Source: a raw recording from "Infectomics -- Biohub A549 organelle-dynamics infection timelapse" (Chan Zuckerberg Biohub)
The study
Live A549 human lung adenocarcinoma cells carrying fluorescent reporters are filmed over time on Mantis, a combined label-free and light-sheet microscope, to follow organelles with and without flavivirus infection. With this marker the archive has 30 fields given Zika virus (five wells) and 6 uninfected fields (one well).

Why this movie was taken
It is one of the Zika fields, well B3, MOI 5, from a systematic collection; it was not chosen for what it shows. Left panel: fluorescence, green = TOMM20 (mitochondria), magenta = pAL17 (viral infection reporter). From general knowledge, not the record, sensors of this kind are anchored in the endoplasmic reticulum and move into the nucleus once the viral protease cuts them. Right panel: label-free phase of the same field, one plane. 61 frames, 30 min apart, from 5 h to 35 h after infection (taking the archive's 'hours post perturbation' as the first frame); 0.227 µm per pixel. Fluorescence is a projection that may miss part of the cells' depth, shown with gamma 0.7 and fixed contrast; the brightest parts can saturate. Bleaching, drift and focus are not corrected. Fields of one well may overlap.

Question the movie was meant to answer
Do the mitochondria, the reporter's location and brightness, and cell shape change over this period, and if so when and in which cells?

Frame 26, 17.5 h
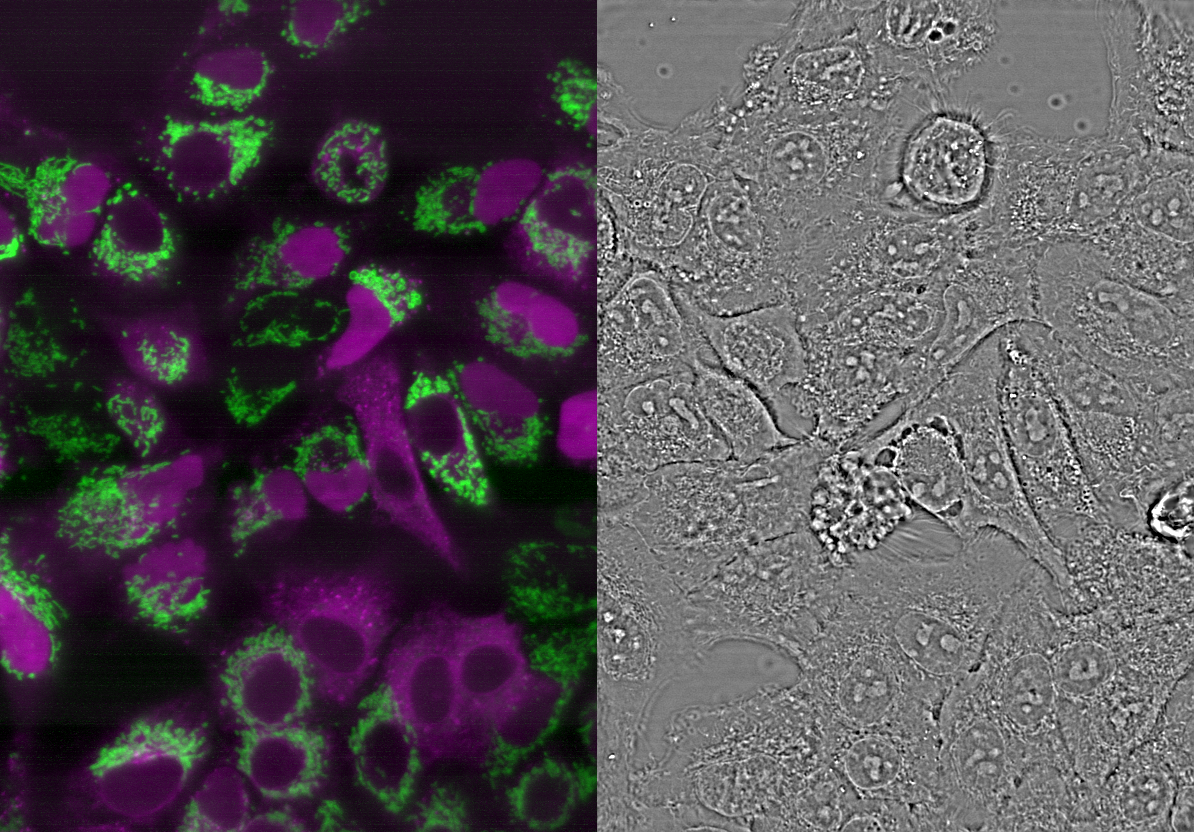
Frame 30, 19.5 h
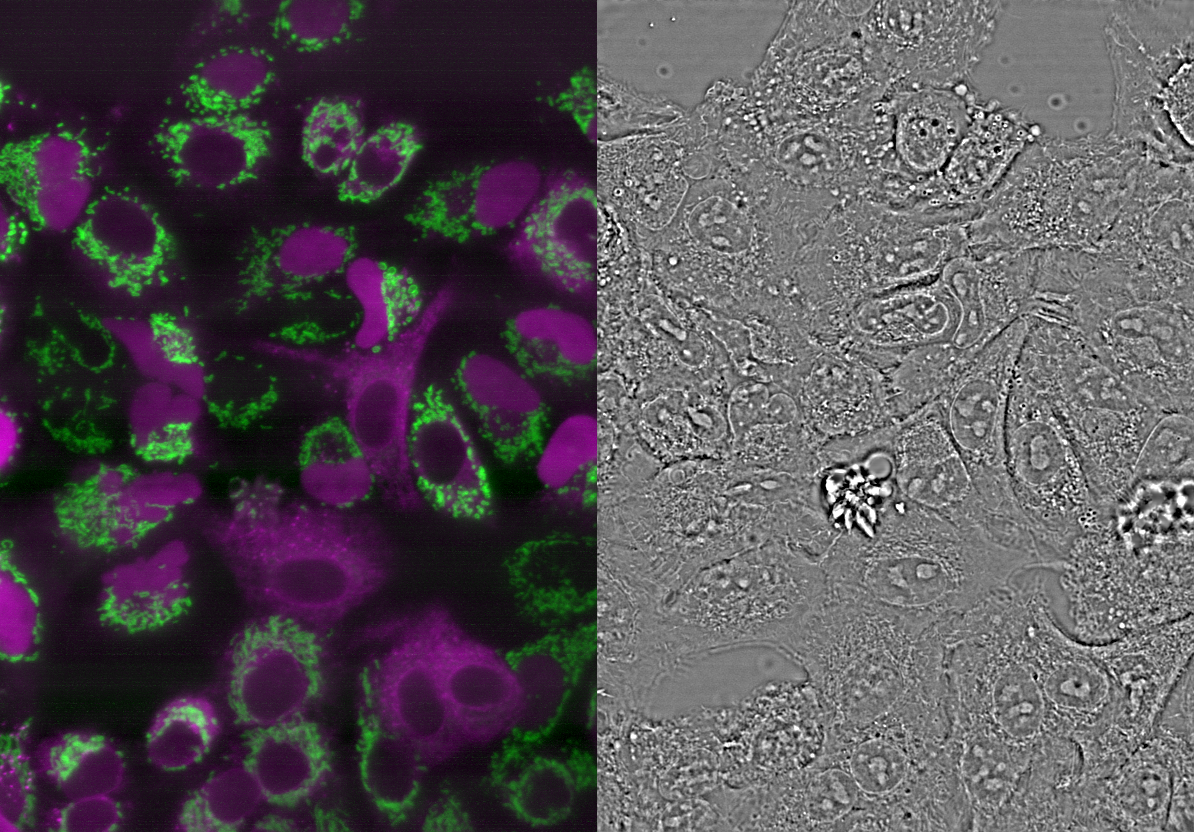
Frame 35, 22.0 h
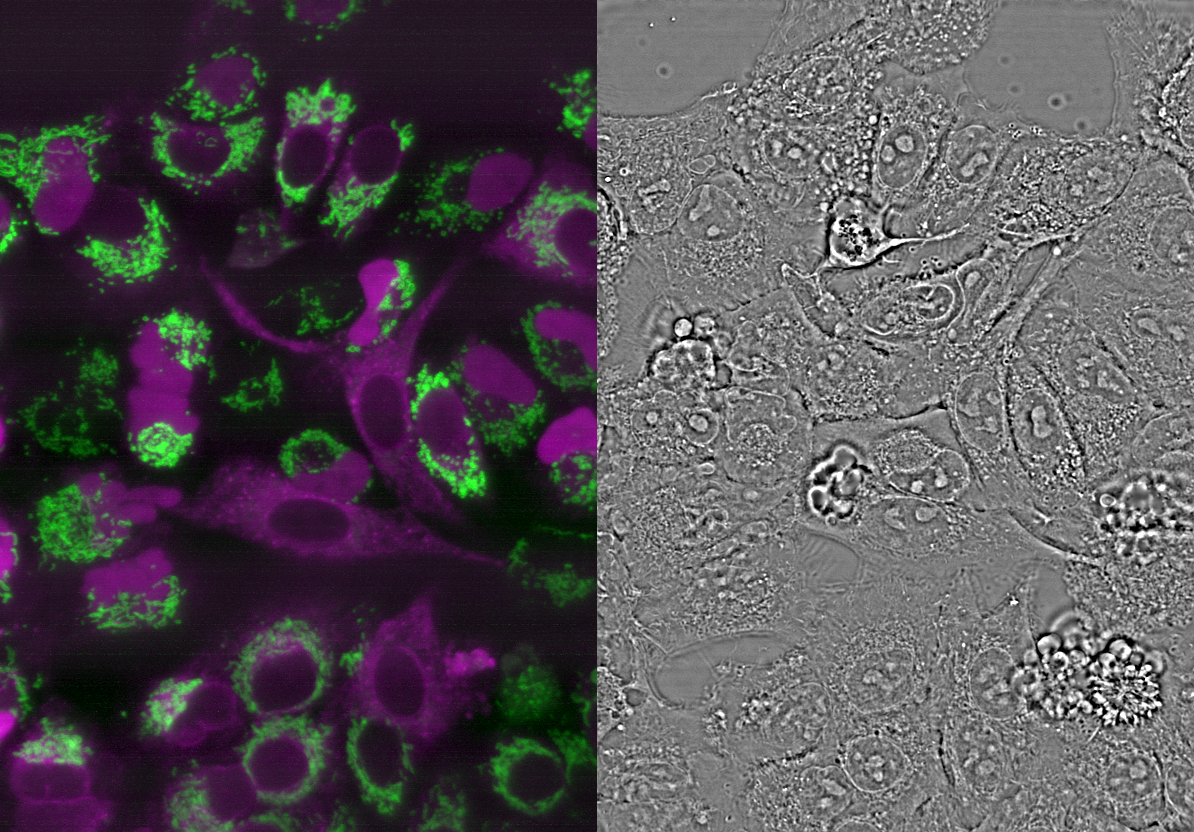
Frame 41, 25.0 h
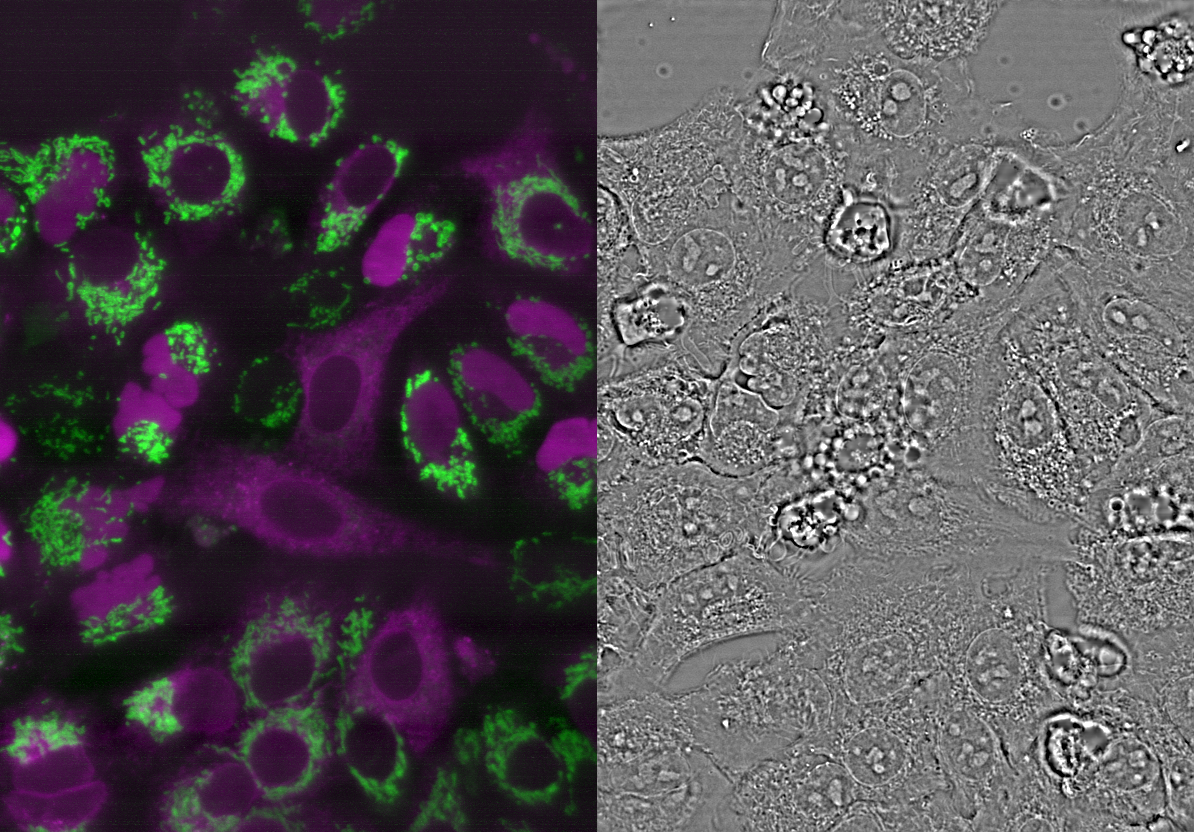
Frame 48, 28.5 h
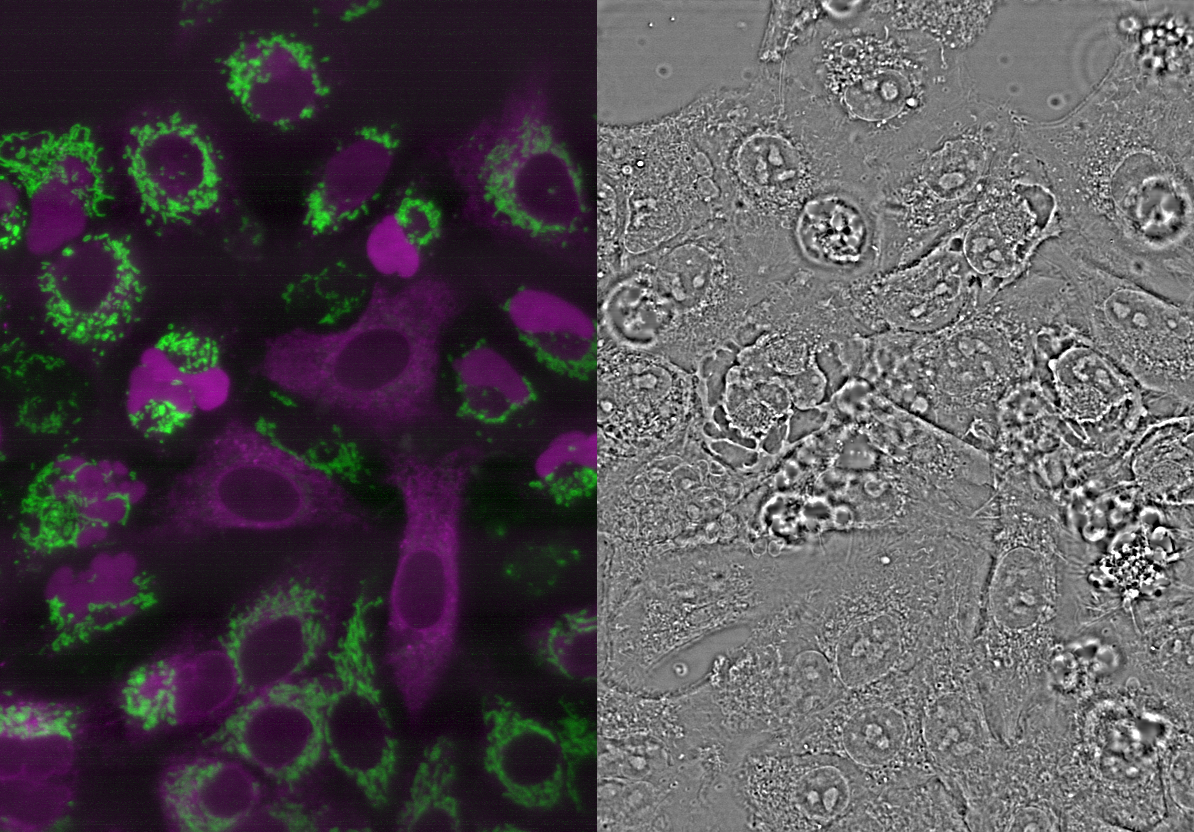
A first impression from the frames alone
Sister nuclei come back together hours after division into one lobed mass between two opposed mitochondrial caps. Two daughters are seen at 17.5 h and sit stacked with separate caps until about 26 h. Between 25.5 and 28.0 h the two lobed nuclei draw together and overlap, while the caps stay on opposite sides. By 29.5-30.5 h phase appears to show one common outline. Late cytokinesis regression through an unsevered bridge, sister-sister fusion, or one cell lying on or inside the other could all give this; choosing among them is inference. Regression many hours after an apparently normal division would be unusual and could be a route to the multinucleate or lobed nuclei linked to Zika.

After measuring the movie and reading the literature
Touching sister nuclei packed closer; fusion not shown
In one filmed pair, two newly divided, virus-reporter-positive nuclei were touching in projection within an hour of division and were packed into one clump about ten hours later as clear spaces opened around them; whether they lay in one cell or two was not tested by any membrane marker.

The decisive test, a membrane between the nuclei, could not be run: these movies hold one phase plane and a fluorescence projection. What follows rests on one pair.

The pair and its lineage are clear. A reporter-positive cell rounds at frame 25 and by 17.5 h has two daughters with a dark phase line between them. Each soon has a reporter-filled nucleus and a compact mitochondrial cap, and the caps stay separate for 17 hours.

The nuclei do not come together from apart. They form one connected region in projection from 18.0 h, with a neck 9-10 µm wide at frames 28-30. Projection and blur can exaggerate this contact. They are packed closer later: cap spacing is 24-26.5 µm from 20 to 26.5 h, then falls from 25.8 to 16.2 µm by 28.5 h and 14.4 µm at 35 h. By eye, a smooth outer line passes both nuclei at 21.5-23 h, before this approach. Stacking in depth could add to the apparent packing.

Clear spaces open beside and between the nuclei from 25 h and later ring the compacted centre. Two neighbouring reporter-positive cells with no merging partner seen show similar spaces, so packing amid spaces is the simplest account of the approach. Vacuolization followed by collapse is described for Zika. Here the cause, and whether the spaces are vacuoles, were not tested.

Several measurements do not support the shrinkage part. The reporter region falls from 383 to about 210 µm², but with mitochondrial pixels excluded the nuclear parts sum to 228, 200, 227, 185 and 178 µm² at frames 36, 42, 44, 48 and 61: the main drop comes with overlap, not before it. The neighbours' nuclear areas recover or are confounded by dimming. Cell area was not measured.

One cell or two stays open. The missing dividing line favours one; unmixed caps and a slit between the nuclei fit two. Nuclear fusion is not shown, since a valley and phase lines persist.

The late approach was seen in 1 of 6 Zika divisions viewed and 0 of 5 uninfected, too few and too hand-picked to compare. An uninfected pair (A2_0007) keeps sister nuclei touching or nearly so, caps outside, within one apparent outline, without collapse, and binucleate cells are present in both uninfected fields. The record has no paper. The nearest opened papers cover Zika vacuoles and abnormal mitoses. What remains new is only this one filmed sequence.

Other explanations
1. State before packing: early cytokinesis regression, one binucleate cell by 18.5-21.5 h (about 0.45). For: no clear dividing line beside the nuclei after frame 27 and a smooth outer line at 34-37; binucleate cells exist without virus at frame 1. Against: caps never mix; cap distance grows from 20 to 26 µm after division; one plane can miss a membrane.
2. State before packing: two cells tightly apposed or overlapping in projection (about 0.4). For: separate caps for 17 h; a clear slit between the nuclei at frames 41-44. Against: at 42-43 the slit appears to have a closed bright outer rim, as a vacuole would.
3. Late regression through an unsevered bridge or sister-sister fusion at 25-30 h, as the finding suggests (about 0.1). For: the late approach is real, and no measurement excludes a membrane lasting to 25 h. Against: contact and, by eye, a smooth outline came first.
4. One cell engulfed by the other (under 0.05): caps lie side by side with no enclosing ring seen.
5. Drift, focus or saturation making the approach (under 0.03): cap distance is relative and no saturated pixels were found in the reporter region. Projection is treated separately: it can create apparent nuclear contact and overlap, but the fall in cap spacing could also include tilting or stacking of the two parts in depth, which these movies cannot show.

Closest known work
Nearest opened: PMC9555206 (passages), Zika-induced vacuoles in neural progenitors; it summarises Monel et al. 2017 (EMBO J), in which ER vacuolization leads to cellular collapse (paraptosis-like). Same: infected cells, clear spaces, compaction. Differs: cell type, no sister pair, and vacuoles identified there but not here. Monel et al. itself, PMC5470047, could not be opened.
PMC5180086 (opened, passages): live imaging of Zika-infected neural progenitors with abnormal mitoses, micronuclei, multipolar spindles and loss of progeny. The passages read do not describe late re-approach of sisters.
PMC4910772 (opened, passages): binucleation by nanotube fibres in the contractile ring. No virus, no late packing.
PMC9640912 (opened, passages): ER-anchored flavivirus protease reporter released to the nucleus; background for this kind of reporter only.
PMC10754076 (abstract only): flavivirus perinuclear main replication compartments; possible cause of indented nuclei, not tested.
PMC4936369 (abstract only): Salmonella blocks host cytokinesis.
Left as new: only the single filmed sequence of touching sister nuclei packed closer in one pair; no new mechanism.

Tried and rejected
Reporter-region area as a measure of nuclear shrinkage: most of its early fall disappears when mitochondrial pixels are excluded, so it is not used as proof. Neighbour nuclear areas as a control for shrinkage: one recovers, one is confounded by dimming. Separating the two nuclei by the narrowest neck: failed at frames 40 and 43-61; no late per-nucleus values are used. Reporter equality as a test of shared cytoplasm: uninformative. Automatic detection of rounded mitotic cells: swamped by debris and edges; divisions picked by eye. Dividing membrane in phase: clear at frame 26, ambiguous afterwards. Not run: whole-cell area, z-stack or membrane channel, count over all 36 fields.

